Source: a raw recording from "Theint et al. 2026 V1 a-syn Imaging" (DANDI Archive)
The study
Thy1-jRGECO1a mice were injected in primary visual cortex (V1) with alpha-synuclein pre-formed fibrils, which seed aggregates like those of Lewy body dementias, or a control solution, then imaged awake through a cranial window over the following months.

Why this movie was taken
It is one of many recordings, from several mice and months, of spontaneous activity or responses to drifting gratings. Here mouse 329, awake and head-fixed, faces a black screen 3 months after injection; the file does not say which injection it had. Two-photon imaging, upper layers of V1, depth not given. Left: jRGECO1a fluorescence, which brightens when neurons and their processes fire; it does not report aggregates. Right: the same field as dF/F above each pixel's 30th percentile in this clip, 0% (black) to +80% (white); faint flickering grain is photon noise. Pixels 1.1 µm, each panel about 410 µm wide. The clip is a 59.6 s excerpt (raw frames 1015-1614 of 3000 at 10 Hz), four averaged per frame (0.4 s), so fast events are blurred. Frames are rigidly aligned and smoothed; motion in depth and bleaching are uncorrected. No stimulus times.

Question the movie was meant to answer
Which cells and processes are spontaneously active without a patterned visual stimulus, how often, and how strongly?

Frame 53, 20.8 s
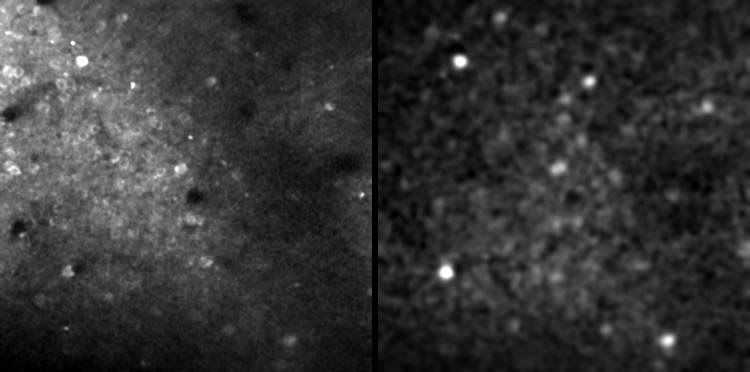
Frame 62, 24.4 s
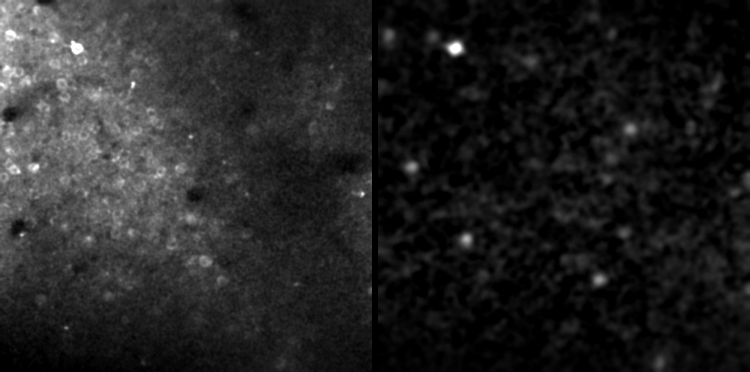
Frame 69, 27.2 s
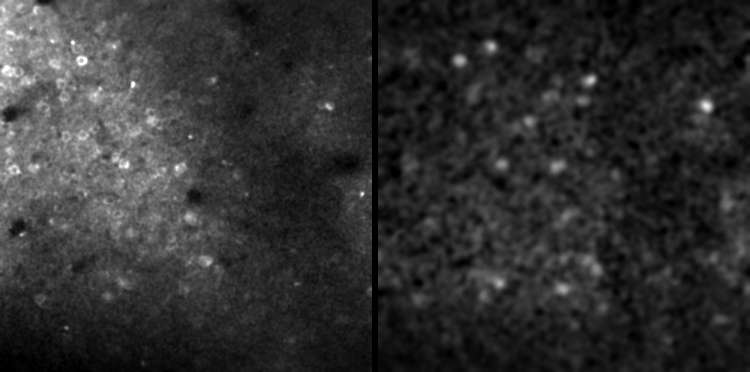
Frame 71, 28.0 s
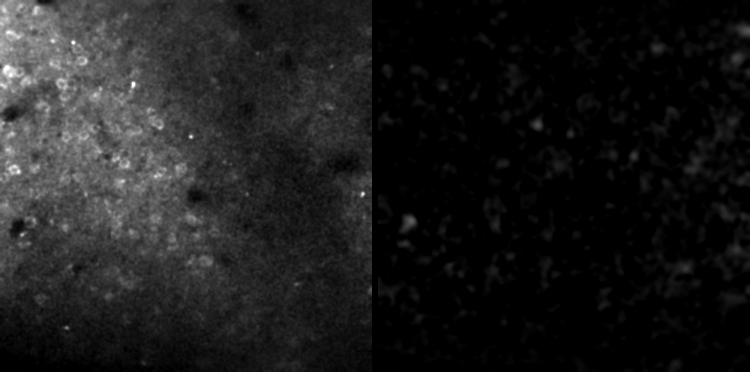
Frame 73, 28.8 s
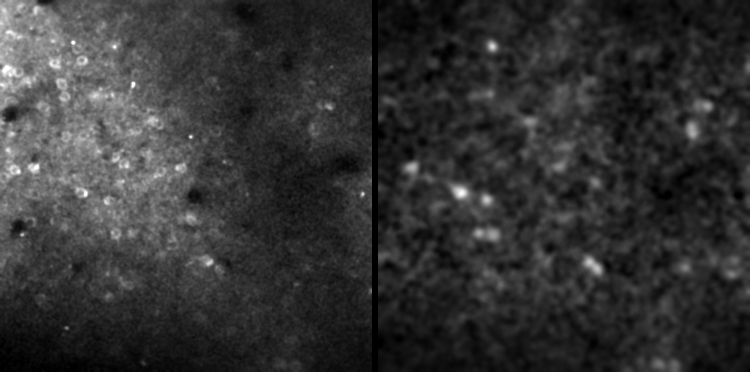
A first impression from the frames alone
One small cell is repeatedly raised in the lull just before the mesh rises: a candidate leader neuron. Seen: this cell is almost the only source raised at 26.4 s before the 26.8 s surge (note 7). It is one of a few faint spots at 35.6 s before the abrupt 36.0 s jump, the clearest source at 40.4 s before the 40.8 s rise, and faintly raised at 57.6 s before 58.0-58.4 s. At 20.4 s it is already saturated as the mesh only begins to lift. The notes flag one lead, but not the recurrence at the same position. Inference: the cell may have a low threshold or receive the shared input early, so it would report surge onset first. It could also help start the surge, but one cell in 0.4 s bins cannot show that. It was picked after looking, and other surges (12.4, 16.8, 28.8, 50.0 s) have no reported lead from it.

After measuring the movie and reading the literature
One V1 neuron may run slightly early
In one minute of spontaneous activity in mouse visual cortex, one neuron beside a dark vessel-like gap was up before at most 4 of 13 shared surges, no better than the luckiest of 203 cells would be, although over the whole clip its signal runs about a sixth of a second ahead of the surrounding tissue.

The tests this claim most needs, unbinned 10 Hz timing over all 3000 frames and stimulation of the cell, could not be run. Of those that could, two came out against it. Before raw-mesh onsets the cell shows no excess, being raised in the preceding bin at 2 of 25 and not raised at 17. And in the frames away from the ones that drew attention, its timing does not survive correction for 203 cells (P=1.0).

The cell itself is real: a ring-shaped soma beside a dark, vessel-like gap, brightening at each quoted time. Motion, focus and the gap do not explain this.

The 'lull' is partly made by the display. The right panel paints everything below the 30th percentile black, so recovering tissue looks silent. In the raw panel the mesh was already turning up at 35.6 and 40.4 s, and at 20.4 s both rise in one bin. A full-bin lead remains at 26.4 and about 57.6 s. By the display's own definition the cell is up before 4 of 13 surges and in 1 of 32 other dark frames: p=0.026 if named in advance, P=0.56 if picked from 203.

One measurement favours the reader. Across the clip, the cell correlates better with the mesh one bin later than one bin earlier, more than any other cell and beyond the best cell in all 134 shifted controls. The interpolated lead is 0.17 s; 90% of cells lie within about 0.05 s of zero. It survives several changes of method, but not deconvolution of the mesh alone. A second cell 263 µm away, not picked by the reader, is nearly as early and is top in the held-out frames, though not significantly (P=0.10).

Excerpting and averaging matter. Sixty seconds chosen from 300 gives few onsets, and a lead below one 0.4 s bin is interpolated. Binning and rigid alignment treat all cells alike, so they should not single one out (inference), but excerpting could let chance do so.

The most economical reading is one or two cells at the early end of a spread of firing times under shared drive. That drive is inferred; behaviour was not recorded here, and initiation is untested. Burst leaders are known from cultures and sequences from V1 spontaneous activity. The preprint could not be opened. The same cell could not be sought in other sessions. This is a weak, preliminary case of a known kind.

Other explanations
1. Selection plus chance: the cell was picked among 203 for its leads. For: dark-frame count P=0.56-0.98; no onset-triggered excess; held-out corrected P=1.0. Against: whole-trace timing beats all 134 shifted controls, with the quoted frames included. About 30%.
2. Slow mesh: diffuse signal could lag cell bodies through slower summation or decay. For: mesh-only deconvolution abolishes the outlier. Against: it would shift all cells, whose median lead is 0 s; the lead also holds against the mean of other cells (rank 3); the cell's own decay is not unusually short (lag-1 autocorrelation 0.62, median 0.43). About 7%.
3. Display floor alone: explains the black surroundings at 35.6 and 40.4 s, not 26.4 or 57.6 s, nor the raw-panel timing. About 4%.
4. Motion, focus, adjacent gap: residual shifts at most 0.25 px; correlation of the cell with shift 0.02, gap 0.05, sharpness -0.14. But bright stable spots follow the mesh at r=0.29-0.62, so the mesh may include gain, depth or bleed-through change. About 3%.
5. Causal initiator: no perturbation; not raised around 17 of 25 onsets. About 1%.

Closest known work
Nearest: PMC3704672 (opened): in rat cortical cultures some neurons consistently fire first in network bursts ('major burst leaders'), and stimulating those sites evokes similar propagation. Same: a neuron early in population events. Differs: culture, electrodes, 1000 bursts, stimulation; here awake V1, 13-25 onsets, no stimulation. Left as new: only a possible sub-frame early timing of one or two cells in one clip.
PMC8376248 (passages opened): two-photon, layer 2/3 pyramidal cells, awake mouse visual cortex; temporal sequences of activation detected and persisting across days, also in spontaneous activity. Does not test single leaders in the passages read.
PMC6557841 (passages opened): mouse V1; pyramidal membrane potential correlates with the ECoG at about zero lag. In line with our population median of 0 s, but a different signal; no early outlier in the passages read.
PMC8643497 (passages opened): fibril-seeded mice, somatosensory cortex, whisking-associated synchrony raised; no leader analysis in the passages read.
PMC10275485 (not opened; abstract opening): model of pattern-completion neurons in V1.

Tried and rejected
Onset-triggered average over all raw-mesh onsets: no lead. Dark-frame count: not significant after allowing for 203 cells. Held-out corrected test: fails, P=1.0. Travelling front: mesh near the cell is not ahead of the whole-field mesh (0.58 at either lag), and the cell leads near and far regions alike. Motion, sharpness, gap, duplicate frames: do not explain its timing. Activity matching: rank 1 of the 40 most active. Event-triggered mesh: rank 1 of 123 but only 4 events. Deconvolution: both signals rank 2, mesh alone rank 1, 8, 22. Same field at 2 or 5 months: no reliable registration. Could not be run: 10 Hz analysis, the remaining raw frames, behaviour, stimulation. Correction: the first draft gave the distance to the second cell as 240 µm; it is 263 µm.

